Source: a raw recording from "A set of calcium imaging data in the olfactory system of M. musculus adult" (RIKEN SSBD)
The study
In vivo two-photon GCaMP imaging in adult mice, from sensory neurons in the nose to mitral/tufted cells in the olfactory bulb. The collection was made to compare activity during nasal airflow (natural breathing, artificial sniffing or continuous flow) and during odors at several dilutions.

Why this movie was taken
It is one odor trial among many. The mouse is alive and tracheotomized, with artificial sniffing at one cycle per 0.6 s (inferred). GCaMP3 reports calcium in mitral/tufted cells, inferred to be dendrites in glomeruli. Acetophenone 1:100 (from the file label) lasts 12 s; onset near 55 s, so offset near 67 s, is inferred, not recorded. Both panels show the same 509 x 24 µm strip. Top: gray fluorescence, fixed contrast. Bottom: blurred dF/F against the 48-53 s mean: black no change, red +30%, yellow +80%, white +150% or more, blue -25%, cyan -50%. The 264 frames, 0.106 s apart, each average 3 scans and cover 48.0-75.9 s of an 81 s recording. There is no motion or bleaching correction and no breathing trace.

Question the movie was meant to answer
Does calcium signal change along the strip around the odor period, and if so where, when and in which direction?

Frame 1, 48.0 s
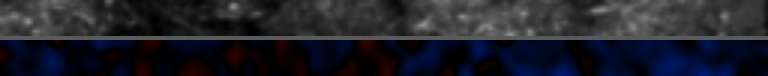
The strip crosses the input layer of a living olfactory bulb, where mitral and tufted cells probably spread their apical dendrites into glomeruli. GCaMP3 fills these dendrites, and several brighter, fine-textured patches separated by darker gaps fit neighbouring glomerular tufts, although the strip is too narrow to outline whole glomeruli. From other work, sensory axons carrying the same odorant receptor converge on one glomerulus and release glutamate onto these tufts. Depolarization and spiking then let calcium in, while periglomerular and other interneurons restrain the response. Airflow alone can also drive sensory neurons, partly through mechanical sensitivity, so mitral/tufted cells may follow each 0.6 s artificial sniff before any odor arrives. Acetophenone will test which tufts are excited, suppressed or unaffected on top of that airflow-driven activity.

Now, about 7 s before the inferred onset, the cells are at rest or ticking over with the sniffs. Calcium lies close to its baseline mean, with only faint rises and slightly broader faint dips, the dips being clearest over some of the brighter tufts. Those dips could be a trough between sniff-driven calcium peaks, but one frame cannot separate that from photon noise or slight tissue movement, and no tuft stands out as strongly active.

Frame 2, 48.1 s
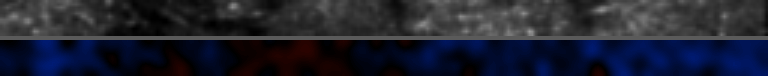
The mitral/tufted cells are still in their pre-odor state, and no tuft has begun a distinct response. Calcium signal sits slightly further below its baseline mean across more of the brighter tufts, by about 4-8%, and the dips now join into a broader band toward one end of the strip. A faint rise persists over the dim gap and the edge of the neighbouring weaker tuft.

If the broad dip is real, the cells are probably between sniff-driven calcium peaks: glutamate release from sensory axons would be waning while pumps and exchangers clear calcium from the dendrites. A dip shared by several tufts fits a common airflow rhythm better than independent spiking. The fine dendritic texture stays within about 0.1 µm of its place, so sideways tissue movement is too small to explain the dip, although a change in focal depth cannot be judged from one plane. Only a return of the same pattern every 0.6 s would support sniff-locked activity.

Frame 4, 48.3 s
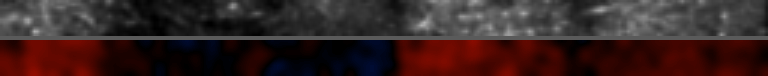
Mitral/tufted dendrites in several glomeruli are now taking in calcium together, well before the odor, so airflow is the likely drive. Within about 0.2 s the brighter tufts swing by roughly 14-18 points, from 4-8% below baseline to 7-12% above it. The tuft beyond the weaker one rises first, with the tuft at the opposite end close behind, and the farthest bright tuft stays lower. Sniff-timed glutamate release, followed by depolarization and calcium entry, could produce this speed; any lag between tufts may reflect different receptor inputs, but needs repeats.

The weaker tuft between them does not join in and slips slightly below baseline, opposite to its earlier faint rise. Its sharp border with the rising neighbour follows the dark gap, as expected if each glomerulus has its own input. Lateral inhibition could lower it, but the dip is near noise. Because whole tufts brighten while their texture stays in place, movement looks a weak explanation for the shared dip and rise.

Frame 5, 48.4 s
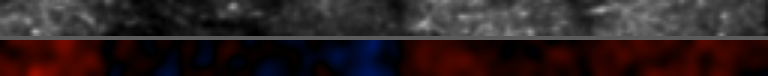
The shared calcium rise is already waning in one glomerulus while it persists in others, so these mitral/tufted tufts do not follow a single time course. The bright tuft beyond the weaker one loses roughly half of its rise in 0.1 s, and parts of it return to baseline. Its dendritic texture dims largely in place, which argues against a simple sideways shift. The farthest bright tuft, which rose later, stays modestly raised, and the tuft at the opposite end stays clearly raised, fitting a lag between glomeruli.

Probably the airflow-driven glutamate input is fading and calcium is being cleared. However, GCaMP3 usually decays over several hundred milliseconds, so noise or a small focus change may exaggerate this fall.

The weaker tuft sinks further below baseline, most clearly beside its bright neighbour. A second frame of decline makes pure noise less likely; lateral inhibition could cause it, as could the trough of an opposite-phase sniff rhythm.

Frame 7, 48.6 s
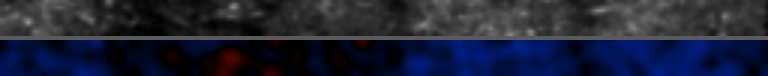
Calcium in the bright mitral/tufted tufts has completed its swing and now sits below its 5 s mean, so the shared airflow-linked rise was brief. Two of these tufts reach or slip just under baseline within about 0.1 s. The one at the opposite end still holds scattered faint rises then, but by 48.6 s all three are about 6-9% low. Because the baseline is an average that includes peaks, this need not mean active inhibition; probably sensory input has paused and pumps are clearing calcium.

The trough returns about 0.5 s after the one at 48.1 s, close to one 0.6 s sniff cycle, which supports a sniff rhythm. The weaker tuft recovers toward baseline as its neighbours fall, fitting either an opposite phase or easing lateral inhibition.

This fall is fast for GCaMP3. The dendrites move sideways by no more than about 0.1 µm, so lateral movement is excluded as a cause; a sniff- or pulse-linked change in focal depth could still dim several tufts together.

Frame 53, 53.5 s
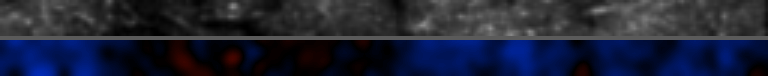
The mitral/tufted tufts are still cycling with airflow and show no sustained change by 53.5 s, about 1.5 s before the inferred odor onset. The three brighter tufts are again about 6-10% below their mean, much as at 48.6 s. They repeat a trough-to-trough swing every 0.6 s, about 14-18 points from trough to peak, matching the inferred sniff period and strengthening the case for a sniff-linked rhythm. In other work, input to mouse glomeruli is likewise locked to the sniff cycle (PMC7378796).

The glomerular order also repeats: averaged over the cycles, the bright tuft beside the weaker one leads, and the opposite-end and farthest tufts follow by about 0.04-0.05 s. Different receptor inputs or local inhibition could set these lags. The weaker tuft again dips faintly as its neighbours peak. Its swing is only 2-3 points, but it recurs from cycle to cycle at roughly the opposite phase, so it is unlikely to be noise alone, though lateral inhibition remains possible.

Sideways movement at the same rhythm is below 0.1 µm. Focus shifts could still contribute, but uniform movement would not easily explain the staggered timing or a tuft that moves the other way.

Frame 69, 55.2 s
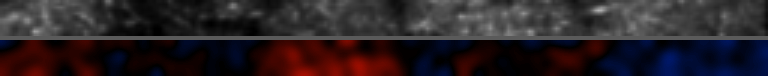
The weaker mitral/tufted tuft now takes in calcium abruptly, possibly the first sign of acetophenone input. It goes from baseline to about 10% above it in 0.1 s, with local patches near 20%, across nearly its full width and ending at the dark gap, as expected for one glomerulus with its own receptor input.

Until about 55.0 s the airflow rhythm ran as before. The weaker tuft rose faintly while the brighter three were low, supporting an opposite phase, then dipped as they peaked. Its new rise comes near that same phase but is several times larger than its usual 1-3%, so odor-evoked glutamate may be adding to an airflow-driven peak.

The opposite-end tuft, partly below baseline a frame earlier, rises to about 5% when a trough was due, and the weaker tuft's bright neighbour recovers to near baseline instead of staying low. The farthest tuft falls on schedule. This glomerulus-specific departure argues against uniform movement, but one frame at an inferred onset cannot establish an odor response.

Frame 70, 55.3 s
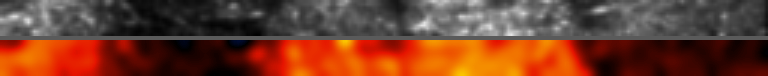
Acetophenone has very probably reached the sensory neurons, because three mitral/tufted tufts now load with calcium well beyond their airflow peaks of 7-13%. In 0.1 s the bright tuft beside the weaker one leaps from near baseline to about 50%, the weaker tuft goes from 10% to about 40%, and the opposite-end tuft reaches a similar 40%. Their dendritic texture brightens in place while the dim gap stays near baseline, so movement is a poor explanation.

Such a steep rise suggests many dendrites firing together: a synchronized volley of glutamate probably depolarizes them and opens voltage-gated calcium channels, perhaps amplified by external tufted cells.

The farthest tuft only climbs from slightly below baseline to about 8% above, with a sharp border against its active neighbour. It may lack a sensitive receptor or simply lag, as it did during airflow. The weaker tuft now rises with its neighbours, so any lateral inhibition is being overridden here.

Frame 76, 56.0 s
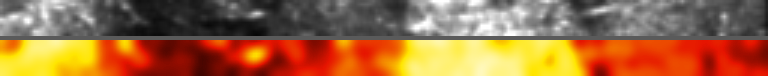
The odor response now appears as sniff-timed calcium pulses riding on a raised floor, at a depth that differs by glomerulus. The bright mitral/tufted tuft beside the weaker one climbs to about 104% above baseline by 55.5 s, sags to 76%, then returns to 106% at 56.0 s. The opposite-end tuft reaches about 87%, dips more shallowly to 75%, and is back at 88%. Each sniff probably delivers fresh glutamate before GCaMP3 and dendritic calcium have recovered, so pulses add to the residue of the last one.

The farthest tuft had only lagged: it climbs to 36% by 55.5 s, drops by about half, and rebounds to 39% at 56.0 s. These peaks exceed its airflow rhythm several-fold, suggesting weaker but real odor drive.

The weaker tuft peaks earliest, at about 50% at 55.4 s, falls to about 27%, and regains roughly 8-12 points with the next sniff. Most of the lost calcium is on its gap side. Inhibition recruited by its strongly active neighbours, or fading sensory input, could explain this.

Small bright structures in the dim gap also gain calcium, reaching about 70% and holding it between sniffs, probably individual tufted-cell processes or somata.

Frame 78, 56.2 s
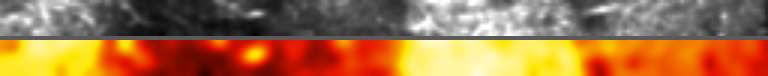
The second odor-phase calcium pulse now peaks in the mitral/tufted tufts, about one 0.6 s sniff cycle after the first, supporting repeated odor-driven glutamate volleys on a raised floor. The bright tuft beside the weaker one reaches about 120% above baseline by 56.1 s and largely holds it at 56.2 s, at 113%.

The farthest tuft goes from 39% to 53% between 56.0 and 56.1 s, including its outermost part, and then stays raised at about 51%. This peak clearly exceeds its first odor pulse of 36%. Residual calcium, slow GCaMP3 decay or growing sensory input could all cause that build-up.

The weaker tuft shares this pulse: its side next to the bright tuft climbs from about 34% to 44% and slips to 38% by 56.2 s. It crests slightly before its neighbour and no longer opposes it, so inhibition by that neighbour is not evident within this sniff. The opposite-end tuft is near 90%, its highest so far, and the small process or soma in the dim gap holds about 75% while its surroundings stay near 20%, so its signal is probably local rather than scattered glow.

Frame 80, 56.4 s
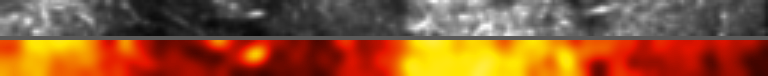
The mitral/tufted tufts are coming down from their second odor-phase calcium pulse, probably because glutamate input pauses between sniffs while pumps clear calcium. The bright tuft beside the weaker one falls from about 113% to 76% above baseline in 0.2 s, and the opposite-end tuft from about 91% to 61%, well under its previous trough of 75%.

The farthest tuft loses about half its rise, from 51% to 27%, and its outermost part reaches about 18%. It now falls almost in step with its bright neighbour instead of holding its calcium as late as in the airflow cycles. The tufts lose calcium signal at broadly similar proportional rates while their texture stays within about 0.2 µm, so clearance after a brief input pulse can account for the fall without a sideways shift, although a sniff-linked focus change cannot be excluded.

The weaker tuft falls with them by about a third, to 24% overall, another sign that it now follows the common rhythm. The small process or soma in the dim gap dims only modestly. Both strongly active tufts remain far above their pre-odor troughs, consistent with residual calcium and slow GCaMP3 decay carrying over between sniffs.

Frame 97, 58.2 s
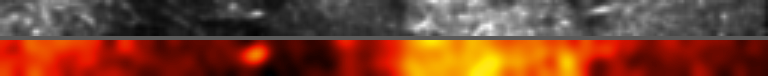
Acetophenone drive continues about 3 s after the inferred onset, but most of the responding cells are now weakening, at different rates. The bright mitral/tufted tuft beside the weaker one still swings with each sniff, with peaks down from 120% to about 108% above baseline and troughs from 76% to 62%. The farthest tuft slips from peaks of 53-55% to about 46%, with troughs near 17-18%.

The opposite-end tuft weakens most: its peaks drop from about 93% to 68%, and its lowest level is now near 34%. Sensory-neuron adaptation or GABA-mediated suppression of sensory terminals could cause this. Such unequal loss argues against a uniform fall in airflow or focus.

The weaker tuft behaves differently. After losing part of its initial rise of about 50% in the first second, it keeps pulsing by about 15-20 points, with peaks of 33-39% and troughs near 20% beside its active neighbour, and lower values on its gap side. Its pulses now peak with the other tufts, so the opposite phase seen during airflow does not hold during odor. The process or soma in the dim gap falls from about 75% to 50-60% and pulses by only 10-15 points, probably reflecting slower calcium clearance.

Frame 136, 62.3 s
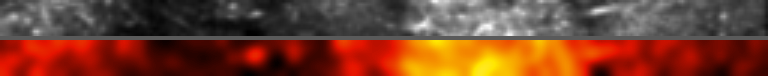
Acetophenone still drives the mitral/tufted tufts about 7 s after its inferred onset, while their responses continue to weaken unequally. The opposite-end tuft has declined most, with sniff peaks now about 50-55% above baseline and troughs of 20-27%, against 93% at first. The bright tuft next to the weaker one still responds most strongly, yet now peaks near 92-95% and falls to about 50%. The farthest tuft keeps peaks near 38-39% but drops to about 10% between them, so airflow is probably still delivering odor.

Sensory-neuron adaptation or presynaptic inhibition could differ by glomerulus. In other work, habituation to a 30 s odor reflected reduced input from the sensory neurons rather than failing bulb synapses (PMC4585128), which favours adaptation in the nose here without proving it. Bleaching or slow focus drift might contribute, but would not readily spare one tuft. The process or soma in the dim gap falls to about 25-40% and pulses slightly, consistent with weaker drive.

The weaker tuft shows no further decline: dendrites beside its active neighbour swing between about 20% and 40%, while its gap side stays lower. Its steady pulses beside a strongly active tuft make sustained inhibition by that neighbour less convincing.

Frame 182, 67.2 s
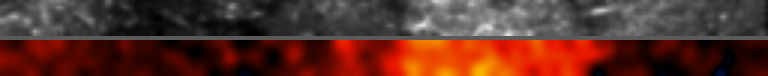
Acetophenone is still driving the mitral/tufted tufts up to its inferred offset near 67 s, and the earlier weakening has slowed. The tuft next to the weaker one still pulses to about 88-92% above baseline and falls to 39-46%, slightly lower than at 62.3 s. The opposite-end tuft has slipped a little to peaks of 46-50% and troughs of 12-20%, while the farthest still reaches 32-36% and clears almost completely between pulses. Most adaptation or presynaptic inhibition may therefore already have developed, leaving a near-steady balance between glutamate input and calcium clearance.

Timing still differs between glomeruli: the opposite-end tuft leads, the bright tuft follows by about 0.02 s and the farthest by about 0.04 s, probably reflecting receptor or local-circuit differences. The weaker tuft has not adapted at all over these seconds. Beside its neighbour its pulses reach about 40-46%, as high as the farthest tuft's or higher, so it keeps a steady input of its own. The gap process keeps only small pulses near 20-30%.

By 67.2 s the tufts are low, with the opposite-end tuft at about 12%, slightly below its previous trough. This is still an expected sniff trough; only a missing next pulse would show odor withdrawal.

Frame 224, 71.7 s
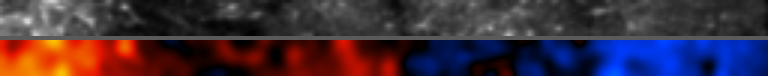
Acetophenone drive ends within one sniff: after the peak at 66.9 s, the pulse due near 67.5 s is missing from the bright, weaker and farthest tufts. The bright mitral/tufted tuft instead decays smoothly from about 42% at 67.2 s to baseline by 67.6 s, with a time constant near 0.3 s, as expected when glutamate release stops and calcium and GCaMP3 relax. It then stays mostly 1-17% below its pre-odor mean, with a small airflow-like pulse.

The farthest tuft drops straight through baseline to about 23% low by 68.0 s and remains 17-27% low, its airflow swing cut from about 14 points to 5. Adapted sensory neurons or lasting inhibition could withhold its airflow input. In other work, suppressed mitral/tufted calcium was nearly always matched by less glutamate, with little evidence for lateral inhibition alone (PMC8059884), so reduced input is the simpler guess.

The opposite-end tuft never misses a beat: it pulses to 39% at 67.4 s and then to 37-50%, matching its late-odor peaks, with troughs of 4-15%. The weaker tuft loses one pulse, then resumes from 68.0 s with peaks of 20-26% that fade to about 16% by 71.7 s, far above its faint airflow rhythm. Lingering odor acting on more sensitive receptors, or rebound after presynaptic inhibition eases, could explain both.

Uniform bleaching cannot explain these opposite changes; their speed, and borders that follow glomeruli, make slow tilted drift an unlikely main cause.

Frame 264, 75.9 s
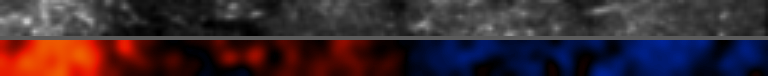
The mitral/tufted tufts are back on an airflow-like rhythm about 9 s after the inferred odor offset, but around levels and with swings that differ from before odor. The opposite-end tuft still peaks near 38-42% above baseline and falls to about 8%. Its swing of about 32 points is nearly twice its pre-odor 18 and as large as late in the odor, so this is not just the old airflow pulse on a raised floor: each sniff now brings in more calcium. Lingering odor, or an input left more excitable, could do this.

The bright tuft next to the weaker one cycles from about 1-5% to 15% low, around 70% of its pre-odor swing, so its airflow input has largely returned around a lower mean. The farthest tuft is recovering: its peaks climb from about 20% low to 6-9% low and its swing doubles from 5 to 10 points, though troughs still reach 17-21% low. That course fits recovery from adaptation or fading inhibition.

The weaker tuft pulses by about 10 points in step with the others, several times its pre-odor swing, so its early opposite phase has not returned; its inputs may have been retimed. The texture holds its place to within 0.1 µm since 71.7 s, so sideways drift does not set these changes, and the sharp sign change at the dark gap fits separate glomeruli. Slow focus change could still shift the mean levels.

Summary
Sensory axons drive mitral/tufted dendrites within separate glomeruli; GCaMP3 reports the resulting calcium entry, while interneurons can restrain it. From 48.0 to about 55 s, three brighter tufts cycled every 0.6 s, from 6-11% below to 7-13% above baseline, fitting airflow-driven input; sideways movement was below 0.1 µm, though focus shifts cannot be excluded. At 55.2-55.3 s calcium rose abruptly, very probably from acetophenone, first in the weaker tuft and last in the farthest. The tuft beside the weaker one reached about 120%, the opposite-end tuft 93%, the weaker tuft about 50%, and the farthest 53-55%. These values are probably underestimates, since the detector offset is not subtracted. Sniff-timed pulses rode on residual calcium. Peaks then fell unequally by 66.9 s: by half at the opposite end, a third in the farthest tuft, a quarter in the brightest, and hardly at all in the weaker tuft after its first second. The pulse due near 67.5 s was missing in three tufts. Afterwards two tufts sat below baseline, with the farthest 23% low within about a second, whereas the opposite-end tuft pulsed on without a gap and still peaked near 40% at 75.9 s.

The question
Yes, and the movie answers it clearly. Calcium rises in all four tufts and in a small gap structure, most strongly beside the weaker tuft and at the opposite end. The rise begins at 55.2-55.3 s, is strong at 56.0 s, continues unequally and ends with the last full pulse at 66.9 s. No tuft shows sustained suppression during odor. After odor, direction differs by glomerulus: two tufts go below baseline, and the opposite-end and weaker tufts keep enlarged pulses. Three further trials of this field show the same sequence and the same signs, so chance drift is an unlikely cause, although depth was not corrected. Odor times are inferred, and without a blank trial, another odor or a breathing trace, neither odor specificity nor exact sniff phase is proven.

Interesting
1. After odor the farthest tuft nearly loses its airflow pulse (swing 14 to 5 points, then 10), while the opposite-end tuft's pulse nearly doubles (18 to 32). The effect is clear and repeats in four trials; its cause is uncertain. Other work found mitral/tufted suppression nearly always matched by reduced glutamate (PMC8059884) and strong lateral inhibition scarce (PMC6367436), so reduced sensory input is a good first guess for the loss, and lingering odor for the gain. Glutamate imaging, odor-clearance measurements and local GABA-receptor block would separate these.

2. The weaker tuft pulses by only 2-3 points before odor, at roughly the opposite phase to its neighbours, but with them during and after it. The phase difference appears in all four trials, so confidence that it is real is moderate to good. Odor may retime its inputs or override inhibition. Sniff-triggered averages, with varied airflow and several concentrations, would test it.

3. Adaptation differs by glomerulus, and the first tuft to respond adapts least after its initial sag. Confidence is good for the difference, low for its cause. In other work, habituation after 30 s of odor was peripheral and similar for strong and weak glomeruli (PMC4585128), so the uneven loss here needs receptor differences or local presynaptic inhibition. Imaging sensory terminals and mitral/tufted dendrites in the same glomeruli, with and without GABA-B block, would show whether the decline begins before or after the synapse.

